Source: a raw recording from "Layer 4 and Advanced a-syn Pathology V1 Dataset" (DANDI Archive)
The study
Alpha-synuclein preformed fibrils, which seed Lewy-like aggregates, were injected into mouse primary visual cortex (V1). Neuronal calcium was then imaged in vivo, in layer 4 at 3-6 months and in a different mouse line at an advanced stage of pathology.

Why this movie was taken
It is one of many runs in the collection, made to follow V1 activity after injection; nobody chose it for what it shows. It is a two-photon recording of a live Scnn1a-Cre:GCaMP8s mouse 3 months after injection; whether this mouse got fibrils or was a control is not stated. GCaMP8s, mainly in layer 4 excitatory neurons, brightens when they fire; it does not label aggregates. The run is labelled DG, read as drifting gratings; stimulus times are not stored. Left: fluorescence, fixed contrast. Right: the same field as dF/F against each pixel's 30th percentile in this clip, 0% (black) to +131% (white); fine speckle is noise and embossed edges are tissue motion. The clip is a 60 s excerpt (raw frames 674-1273 of 1500, 10 Hz), 4 raw frames averaged per movie frame, so 0.4 s each and faster events are blurred. Frames were rigidly aligned (up to 2 px) and smoothed. Scale not recorded; orientation may be rotated or mirrored.

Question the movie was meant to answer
Which cells in this field change in calcium signal during the run, when, how strongly, and are the changes shared between cells?

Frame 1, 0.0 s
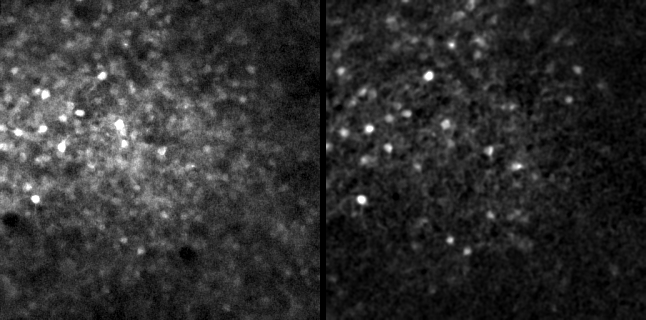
Layer 4 excitatory neurons are the main input stage of V1: they receive visual signals from the thalamus (dLGN), excite one another locally and pass activity on to layer 2/3. In mouse V1, many respond to only some grating directions, so drifting gratings normally recruit changing subsets of cells. When a neuron fires, calcium enters through voltage-gated channels and GCaMP8s brightens; the signal then fades as calcium is cleared and the sensor unbinds. Alpha-synuclein seeding could disturb this by altering transmitter release or excitability, but this mouse's treatment is unknown and aggregates are unlabelled, so the movie can show activity, not its cause.

At this moment the population is sparsely active. Roughly twenty somata stand clearly above their own baselines, and a few approach or exceed the +131% ceiling, while most of the densely packed cells and neuropil stay near baseline. The active cells are scattered among quiet neighbours, as expected where mouse V1 mixes tuning preferences. Some neurons that are bright in raw fluorescence rise only modestly in dF/F, so their brightness probably reflects expression or sustained calcium. Round unlabelled gaps are probably blood vessels. One frame cannot show whether the active cells started together or are responding to a grating.

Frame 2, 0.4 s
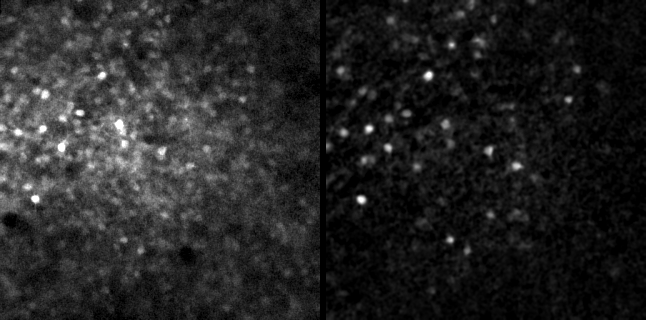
The same sparse group of layer 4 neurons stays active, but most of it is fading rather than being replaced. Several moderately active somata on the densely labelled side dim, as does one of the lower pair, while the strongest cells stay at or near the ceiling, where a small decline would be hidden. No clearly new group joins; one cell on the sparser side may rise slightly, but the change is within flicker.

The neuropil between the somata also falls. It pools calcium from many dendrites and axons, plus out-of-focus cells, so this could reflect a shared drop in local activity, though a slight focus shift could dim it too. With GCaMP8s, signals typically fade over several hundred milliseconds after firing, so the dimming cells have probably fired less recently, and the persistent ones may still be firing or may have started from a higher peak. A common grating response ending is possible but cannot be tested without stimulus times.

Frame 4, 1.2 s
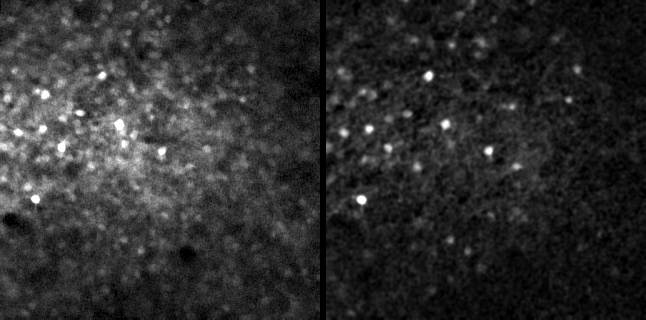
Two neurons near the middle of the field fire anew while the rest of the active group divides: some cells recover and others keep fading. Both cells jump from moderate dF/F to the ceiling by 0.8 s and hold there at 1.2 s. GCaMP8s rises quickly, so each probably fired a burst within one 0.4 s step, and continued firing or slow calcium clearance could sustain the signal.

At 0.8 s, thin processes beside these two cells also brighten, then fade by 1.2 s. They are probably dendrites or axons carrying calcium, which clears faster from thin processes than from the soma, though their parent cells cannot be traced. Neuropil climbs back to about its level at 0.0 s by 1.2 s, reversing its earlier fall, and several dense-side somata recover with it, suggesting renewed local activity, or a small focus shift. Meanwhile the lower pair and a neuron toward the sparser side dim, so the rise is not shared by all cells. Shared input or a direct connection could explain the joint onset, but one coincidence cannot distinguish these from chance.

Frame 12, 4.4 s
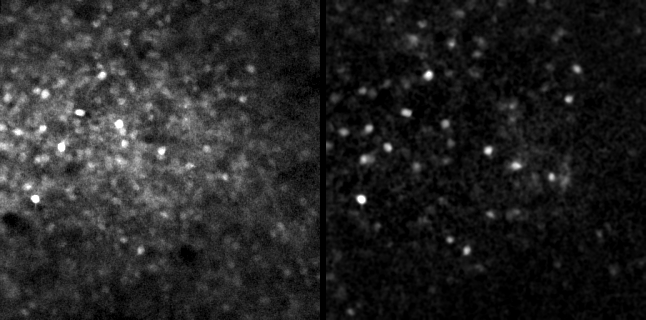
Different layer 4 neurons fire one after another here, so the active subset turns over while a few cells stay high. An oval soma on the densely labelled side climbs sharply to the ceiling at 1.6 s, stays there to 3.6 s and declines from 4.0 s, so it probably fired repeatedly for about two seconds. A neuron on the sparser side builds over the same period but is still strong at 4.0 s. The lower pair rises in sequence, one peaking near 3.2 s and its partner brightest at 4.4 s, which argues against one common drive to both.

The two central neurons dim by 2.4 s and rise again together at 3.2 s; then one fades while the other holds. This repeat modestly favours shared input, but linear edges appearing at 1.6-2.8 s suggest tissue or focus movement, which could deepen their dip. By 4.4 s neuropil has fallen while individual somata remain active, consistent with less widespread local activity.

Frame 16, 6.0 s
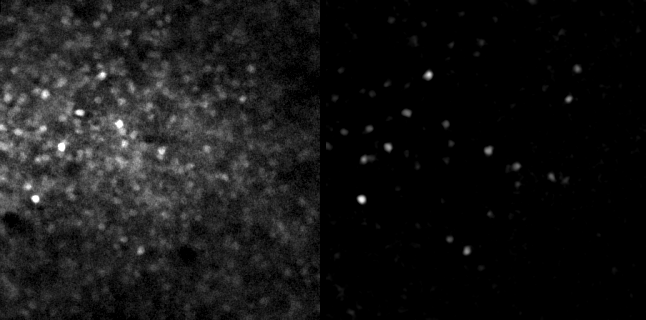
The layer 4 population quiets broadly here, with no strong new cell recruited. Neuropil changes little to 4.8 s, then falls steadily; by 5.6-6.0 s, even its flicker lies mostly below baseline, and the raw fluorescence dims as well. Both central neurons decline together, as do the oval soma and several weaker cells. Their gradual fade over more than a second suggests that firing tapered off, rather than stopping at once.

The decline is uneven: the strongest soma on the densely labelled side slips only from the ceiling to about +104%, and one near the field's edge stays near the ceiling, so these two probably continue firing. A drop in shared thalamic or local excitatory input would fit, including the end of a grating response. Because the dimming reaches the sparsely labelled region too, a focus or illumination change may contribute. Falling neuropil also lowers the signal measured over each soma, so some of the shared decline may not reflect the cells' own firing.

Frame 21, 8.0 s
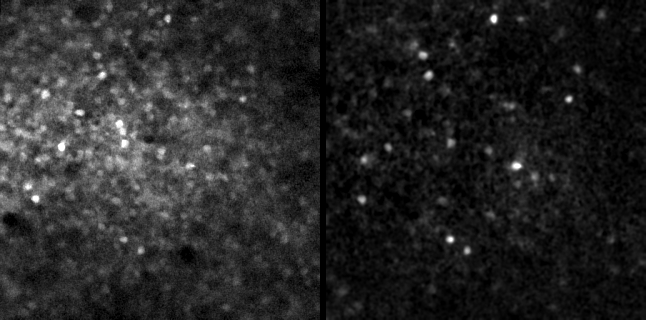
A new set of layer 4 neurons takes over as the lull ends, while several earlier cells keep fading. A nearly silent soma at the field margin first brightens at 6.8 s and reaches the ceiling by 7.6 s; a cell near the centre climbs over the same period. One of the lower pair also rises from 6.8 s and overtakes its partner, and a neuron on the densely labelled side joins at 7.6-8.0 s. These staggered climbs suggest repeated firing rather than one synchronous burst.

Neuropil recovers too, first on the sparser side at 6.8-7.2 s, then across the field, consistent with renewed shared input such as a new grating. Tissue displacement appears by 7.2-7.6 s, so focus may contribute; in other studies, running both moves the brain and raises V1 activity. Yet the previously persistent cell near the edge dims against this rising background, so its decline is probably genuine and recruitment selective. The oval soma also fades until 7.6 s, but brightens again slightly with the background at 8.0 s.

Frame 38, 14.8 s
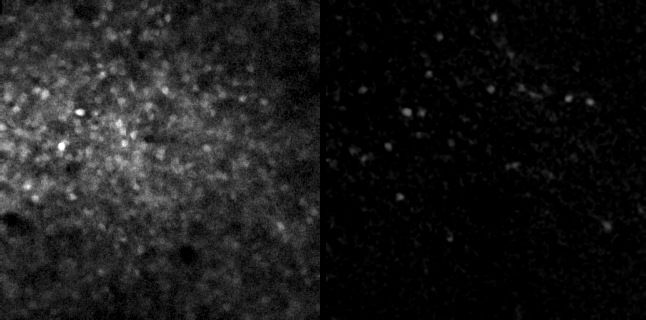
The layer 4 population replaces its active set gradually, then falls into another broad lull. The cell near the centre leaves the ceiling after 8.4 s, flares again to about 11.6 s and fades from 12.0 s. A soma on the densely labelled side joins at 8.8-9.2 s, two more toward and within the sparser side appear by 12.0 s, and an oval soma and another below it brighten strongly by 13.6 s. Changing grating preferences could produce this turnover, as could ongoing local activity.

Neuropil dips at 10.0-10.4 s, peaks at 11.6-12.0 s, rises weakly at 13.6 s and is low by 14.8 s. In the sparser region, rises near 4.0, 8.0 and 11.6 s are about 4 s apart, which hints at a repeating stimulus; in layer 2/3, neuropil follows gratings more reliably than single cells do (PMC5519560). Focus or light level may still contribute. The margin soma stays strong through the 10.4 s dip, suggesting repeated firing over several seconds. By 14.8 s it and nearly every active soma have weakened, so their apparent loss probably combines reduced firing with the field-wide drop.

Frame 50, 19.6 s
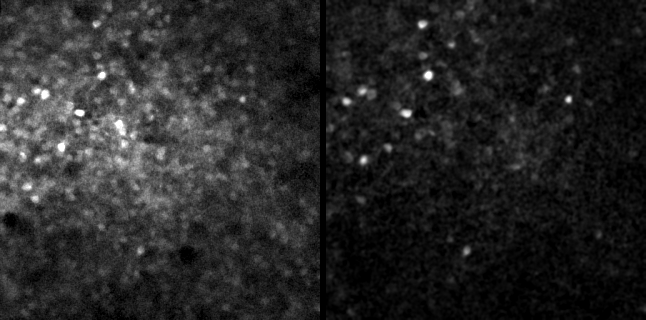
The layer 4 population emerges from its lull cell by cell, and only later does activity spread more widely. Almost all somata are weak at 15.6 s. Neuropil rises weakly and briefly at 16.0 s, and by 16.4 s one soma on the densely labelled side jumps up and then stays raised. A nearby neuron peaks around 17.2 s and fades by 19.6 s, suggesting a brief burst, while another climbs from 17.2 s to the ceiling by 18.8 s, more consistent with sustained firing. The oval soma recovers at 18.0 s, dips, then strengthens again, and two somata, one in the sparser region, stand out from 19.2-19.6 s.

The first two cells stay bright as neuropil sinks to its trough near 17.2 s, so they outlast that weak shared rise, which may have helped start them. Neuropil begins recovering on the dense side by 18.0 s and is raised across much of the field at 19.6 s, probably through growing shared input, though focus could contribute. Rises at 16.0 and 19.6 s again fall about 4 s apart, as did those at 4.0, 8.0 and 11.6 s, so a repeating stimulus gains support even though the rises differ greatly in size.

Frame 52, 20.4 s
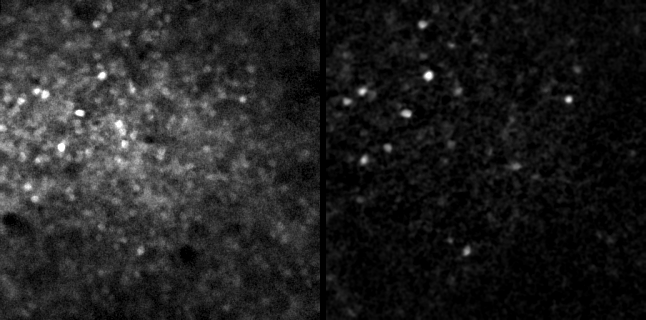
The broader layer 4 activity proves brief: neuropil stays raised through 20.0 s, most clearly toward the middle of the field, then falls within one 0.4 s step, while a small set of neurons remains active. Many weakly raised somata fade with it, and the oval soma, the cell near the upper margin and one cell at the dense edge also dim. Their firing has probably slowed, though losing the neuropil signal over each soma lowers their apparent response too.

The drop does not silence every cell. The strongest soma on the densely labelled side stays near the ceiling, where a small decline would be hidden, and the bright neuron in the sparser region and a lower soma largely hold. A small spot near the centre becomes slightly clearer as its surroundings darken, so new firing there is uncertain. A brief shared input ending would fit, with some cells still driven or clearing calcium slowly; a focus shift could contribute to such an abrupt, widespread fall.

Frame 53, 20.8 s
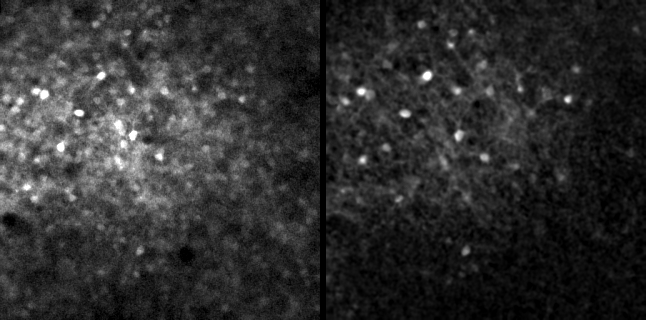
Layer 4 activity widens abruptly, with strong firing in a few neurons and a weaker rise in the network around them. Within one 0.4 s step, two somata near the middle of the field go from barely detectable to clearly active, the upper one more strongly, probably each after a burst. Several other somata on the dense side brighten moderately, while the strongest cell there stays near the ceiling. The upper-margin cell dims against this rising background, so recruitment is selective.

Neuropil and fine processes brighten across the dense and central regions but much less toward the lower and sparser parts, which fits shared thalamic or local excitatory input. The field shifts slightly and a vessel outline sharpens, so focus may add to the rise, but would less easily explain the two sharp onsets. The fall at 20.4 s now looks like a dip rather than the end of the broader activity, and the small central spot noted then did not develop.

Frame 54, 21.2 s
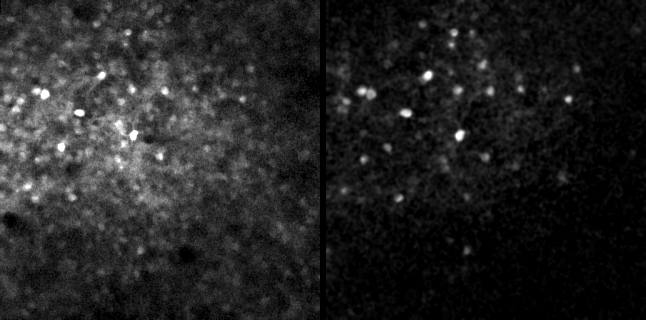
The neuropil rise collapses within 0.4 s while several neurons keep climbing, so layer 4 activity narrows again to individual cells. The two central somata that began together now part: the upper one reaches the ceiling, probably through continued firing, while the lower fades, consistent with a briefer burst. The oval soma strengthens, as do a cell near the upper margin, several toward the middle and one lower on the dense side. In a touching pair there, one cell brightens as its partner dims slightly. Rising against a falling background, these somata are probably truly active, though the slow somatic calcium signal may also lag a burst begun at 20.8 s.

A fine process beside one central-side soma fades while that soma persists, as expected if thin processes clear calcium faster. A brief shared input with some cells outlasting it would fit. However, the sparse region darkens too and a vessel outline blurs again, so a focus shift probably exaggerates both the 20.8 s rise and this fall.

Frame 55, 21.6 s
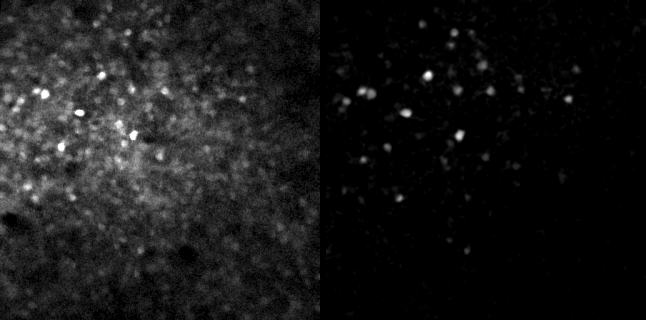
The layer 4 population drops into another lull without recruiting a new group. Most neuropil falls below its baseline within 0.4 s, while largely the same somata remain active but dimmer. The strong central soma comes down from the ceiling, and the oval soma and the brighter member of the touching pair also decline. Their short-lived rise fits a burst around 20.8-21.2 s, with GCaMP8s now fading as calcium clears, although some may still be firing more slowly.

The losses are uneven. A soma below and beside the central one and another toward the sparser region fade strongly, whereas the strong soma on the dense side above the oval cell changes little, so it has probably kept firing. Reduced shared excitatory input could explain the neuropil fall, but the sparse region darkens too, and some somata and a vessel gap look sharper in raw fluorescence. A focus shift therefore probably adds to the drop, and the common dimming cannot be read as synchronized silencing.

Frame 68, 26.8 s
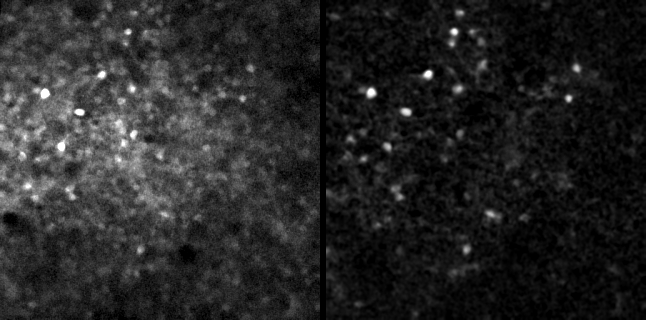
The layer 4 population recovers from its lull, but different neurons now carry the activity. Dimming deepens to 22.4 s; by 23.2 s neuropil rises across both dense and sparse regions, consistent with renewed shared input or a focus change, and then varies without bringing back every cell. The central soma that peaked at 21.2 s falls to about half its peak by 22.8 s and then only wavers at or below that level, so its burst was probably not renewed.

In the touching pair, the formerly dimmer cell climbs from 23.2 s and stays near the ceiling from 24.4 s, while its partner holds a moderate level to 25.2 s and then fades. Their divergence argues against focus or a single shared drive, and the climb suggests repeated firing. The upper-margin cell strengthens by 23.2-24.0 s and persists, whereas a neuron between it and the central soma peaks near 24.0 s and eases. The oval soma recovers, dips and rises again; the strong cell above it never drops out. At 26.8 s an elongated soma near the dense region's lower border newly stands out, probably after a burst, though concurrent neuropil brightening leaves a focus contribution possible.

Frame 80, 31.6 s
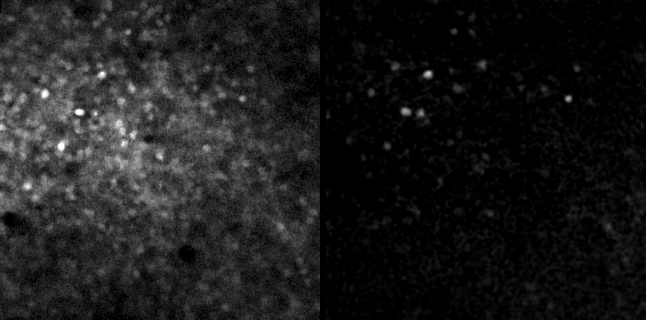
The layer 4 population sinks into another broad lull, and only a few neurons stay clearly active. Neuropil is highest at 27.6 s, though linear edges then suggest tissue movement. After a second rise at 28.8 s it drops steeply by 30.0 s, recovers partly at 30.4 s and falls again in the dense region, which fits waning shared excitatory input.

Cells leave the active set at different times. A dense-side neuron at the ceiling at 26.8 s, the late-rising member of the touching pair, fades by 28.4 s while the oval soma holds the ceiling from 27.2 to 28.8 s. The oval soma, the upper-margin cells and the elongated soma weaken by 29.2 s, the elongated one consistent with a brief response. The strong cell above the oval soma and one in the sparser region decline more slowly and remain clear, so they probably keep firing.

At 31.6 s a small soma beside the oval one, weakly active near 29 s, brightens against the falling background, suggesting a local burst. The far sparse region rises slightly as the dense side dims, arguing against uniformly lower illumination, although uneven focus change remains possible.

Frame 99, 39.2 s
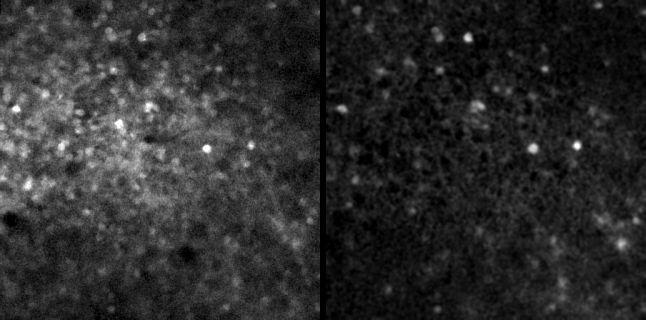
The layer 4 population reaches its deepest lull so far, then restarts with an almost entirely different set of neurons. Dense-side neuropil falls further by 32.8-34.0 s and stays low through 36.8 s. The strong soma above the oval one and the persistent cell in the sparser region fade over several seconds, longer than GCaMP8s normally takes to decay, so their firing probably tapered off. Neither returns here, nor do the other leading cells of the first half-minute.

The sparse region brightens briefly near 32.0 and 36.0 s with little change on the dense side, extending the roughly 4 s rhythm of shared rises. A small group near the upper margin becomes faintly active with the second of these. By 38.0 s a sparser-side neuron fires strongly while its neighbour is still weak; the neighbour then climbs steeply by 39.2 s, suggesting staggered bursts. Neuropil rises first in the central and sparser regions, then across the field, as a central cluster and somata in the far sparse region join. Renewed shared excitatory input, perhaps a grating, would fit. So complete an exchange could follow a change of stimulus or brain state, but a shift of a few micrometres in depth could also swap which cells are sampled.

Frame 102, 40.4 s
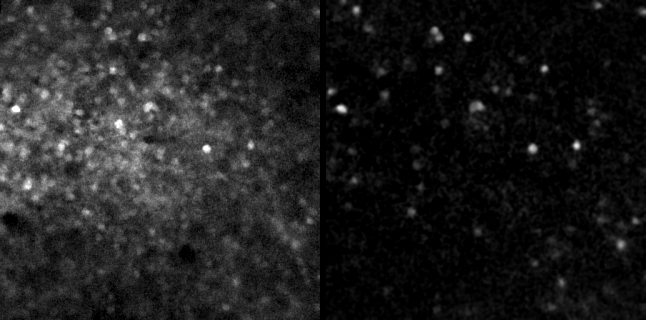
The restarted layer 4 activity narrows to individual neurons: the shared neuropil signal collapses while several recently recruited cells keep most of their rise. Neuropil stays raised through 40.0 s, then drops within one 0.4 s step across both dense and sparse regions. Before that drop, a soma at the dense edge climbs from moderate to near the ceiling by 40.0 s and stays there, and its neighbour first stands out at 39.6 s. A pair near the upper margin and two somata below them also strengthen to 39.6-40.0 s, probably through added bursts, and most then ease, although one of the pair keeps rising slowly. These cells remain clear against the darkened background, so they are probably truly active.

The two sparser-side neurons stay strong and lose no more than about a fifth of their signal at 40.4 s, so their staggered onsets led to overlapping activity. Diffuse patches in the far sparse region fade more than the soma beside them, as expected if those patches are mostly neuropil. Shared input ending would fit, but such an abrupt, field-wide drop, like those at 20.4 and 21.2 s, could include a focus shift.

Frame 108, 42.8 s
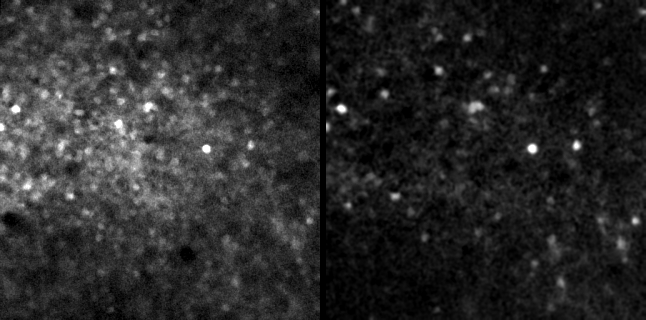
The layer 4 population bottoms out, then re-engages selectively. Neuropil is lowest at 40.8 s, begins rising at 41.2 s and spreads by 41.6 s, reaching the far sparse region more clearly by 42.8 s. This growth fits returning shared excitatory input, although the central vessel gap blurs, so focus may contribute.

The two sparser-side neurons fade until 41.2 s, then rise together at 41.6 s. Both reach the ceiling by 42.0 s and stay there, probably by repeated firing, so any further difference between them is hidden. A central cluster jumps in the same step, peaks around 41.6-42.0 s and eases to a moderate level, as if an initial burst gave way to weaker firing. A soma low on the dense side and another at the field's edge join by 42.0 s.

One dense-side neuron is already climbing at 40.8 s, when neuropil is lowest, and peaks near 41.6 s before weakening. The upper-margin pair also ends dimmer, so recruitment is not uniform. The dense-edge cell stays strong throughout, probably still firing.

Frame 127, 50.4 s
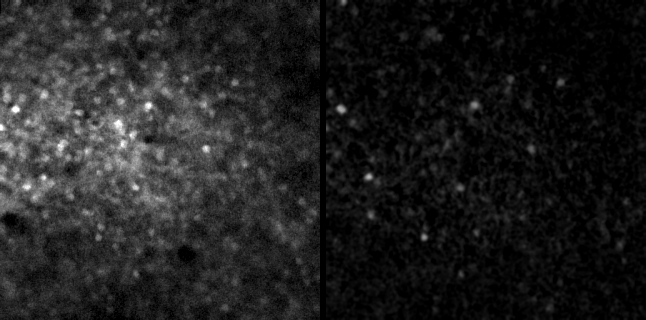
The layer 4 population hands activity to another set of neurons across a brief lull, then sinks into a new one. The two sparser-side neurons are strong together at 44.0 s. The neighbour then fades by 48.0 s while the brighter cell dims stepwise to 50.4 s, too slowly for GCaMP8s decay alone, so its firing probably tapered off.

Neuropil is lowest at 44.8-45.2 s, jumps at 45.6 s and peaks by 46.4-46.8 s. In that same first step two moderately active cells jump together: a soma below the dense region reaches the ceiling and another low on the dense side nearly does. Their joint rise with the neuropil fits shared input recruiting both, and each then holds the ceiling for about three seconds, suggesting repeated firing; the first weakens after 48.4 s and the second after 49.2 s. The central cluster narrows to one soma, so its members are not locked together.

By 50.4 s neuropil and nearly every soma dim, including the long-active dense-edge cell. Reduced shared input would fit, though focus may contribute to so widespread a drop.

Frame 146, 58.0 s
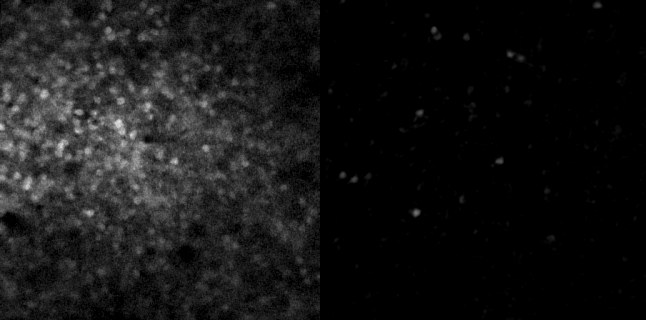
The layer 4 population exchanges its last persistent cells for two strongly firing neurons, then sinks into a very deep lull. Neuropil recovers on the dense side to about its 46.8 s level by 52.4 s, with less change in the sparse region, yet the dense-edge cell and others still active at 50.4 s fade, so this rise does not sustain them. Small tissue shifts at 51.2-52.0 s may contribute to it. As neuropil falls away again, a soma below the dense region jumps to the ceiling at 53.6 s, and another beside the central region follows at 54.0 s and nears it at 54.4 s; both were barely detectable at 52.8 s. Each probably fired a strong burst. Their decline to 58.0 s outlasts normal GCaMP8s decay, suggesting that some firing continued. Onsets one 0.4 s step apart, during low neuropil, do not need a field-wide drive.

A dense-side soma brightens from 52.8 to 54.0 s and fades. Weaker activity appears near the upper margin by 54.4-55.6 s and in three neighbouring dense-side somata by 55.6 s; traces of both persist at 58.0 s. Neuropil darkens first in the sparse region, then everywhere. Reduced input may contribute, but raw fluorescence also dims and small gaps among dense-side cells look sharper, so a focus change probably exaggerates the silence.

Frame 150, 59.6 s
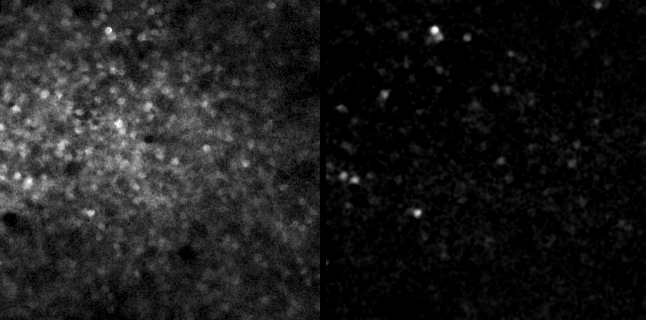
The layer 4 population begins to leave its deep lull through a few cells, and only then does weak activity return across the network. Neuropil is lowest at 57.6-58.4 s, yet a dense-side soma first appears at 58.4 s and strengthens to 59.6 s, so its onset does not depend on the field-wide rise. The brighter upper-margin cell climbs from 58.8 s to the ceiling by 59.6 s, probably through repeated firing, while its touching neighbour rises less. Two of the three neighbouring dense-side somata strengthen; the third stays weak.

The two neurons that fired within 0.4 s of each other near 54 s now part: the one below the dense region rises again, while the one beside the central region stays weak, which weakens the case for a shared drive. Neuropil jumps mildly at 59.2 s, fitting returning excitatory input, but the tissue shifts in the same step and gaps among dense-side cells soften, so refocusing probably contributes. The clip ends before any wider recruitment is clear.

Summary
Layer 4 excitatory neurons relay thalamic input into V1 and excite one another. When they fire, calcium enters and GCaMP8s brightens. Here, activity stays sparse and its members keep changing. About twenty somata are active at 0.0 s. A margin soma and others take over by 8.0 s; the oval soma, the strong one above it and a central one dominate at 21.2 s; two sparser-side neurons lead from 38-44 s, beside a dense-edge cell; two more fire at 53.6-54.4 s; and a few cells restart at 58.4-59.6 s. Deep lulls come near 6, 15-17, 22, 32-37, 41 and 53-58 s. The largest turnover is at 34-37 s: of 105 bodies measured, 51 are clearly strongest before it and 47 after. Some cells rise within 0.4 s, probably in bursts; others stay high for many seconds, suggesting sustained firing.

Beneath this, neuropil rises about every 4 s, most clearly in the sparse region (4.0, 8.0, 11.6, 16.0, 19.6, 23.6, 27.6, 32.0, 36.0, 39.2, 43.2, 46.8, 52, 56 s). Two other runs of this mouse and one of another share this period, so it probably follows the visual stimulus. In other work, neuropil follows gratings more reliably than single cells (PMC5519560).

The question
The movie answers this partly. It shows which cells change and when: compare 0.0, 8.0, 21.2, 39.2 and 59.6 s. Strength is only approximate. The strongest cells reach the +131% ceiling, neuropil and focus alter each value, and the within-clip baseline understates cells active for most of the clip.

Changes are shared mainly in neuropil, which rises and falls nearly in step across the field. Most somata follow their own time courses, and few show the 4 s rhythm beyond chance. Some pairs rise together (0.8, 20.8, 41.6, 45.6 s) and then diverge. Without stimulus times or treatment, neither individual grating responses nor synuclein effects can be assigned.

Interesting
1. Almost the whole early set, including the strong soma above the oval one, fades by about 36 s and does not clearly return, while another set takes over. A new stimulus or brain state could do this. Slow axial drift could too: large vessels keep their size and the central gap is visible throughout, but fine texture and small gaps change modestly. Confidence in the exchange is high, in its cause low. Test with a structural red label, z-stack matching and cell-attached recording.

2. Somata start firing during neuropil lows at 53.6 and 58.4 s, and others outlast its sudden falls at 21.2 and 40.4 s. Individual cells may be driven partly independently of shared input. Confidence is moderate, because focus shifts affect neuropil. Test with neuropil subtraction, axial motion correction, and running and pupil records.

3. Neighbours change their relationship: the touching pair diverges at 24.0-25.2 s, whereas the sparser-side pair starts staggered at 38.0-39.2 s but rises together at 41.6 s. Nearby cells may share some inputs while differing in tuning. Confidence is low, as events are few. Test with repeated gratings, tuning curves and trial-by-trial correlations, comparing fibril-injected and control mice.

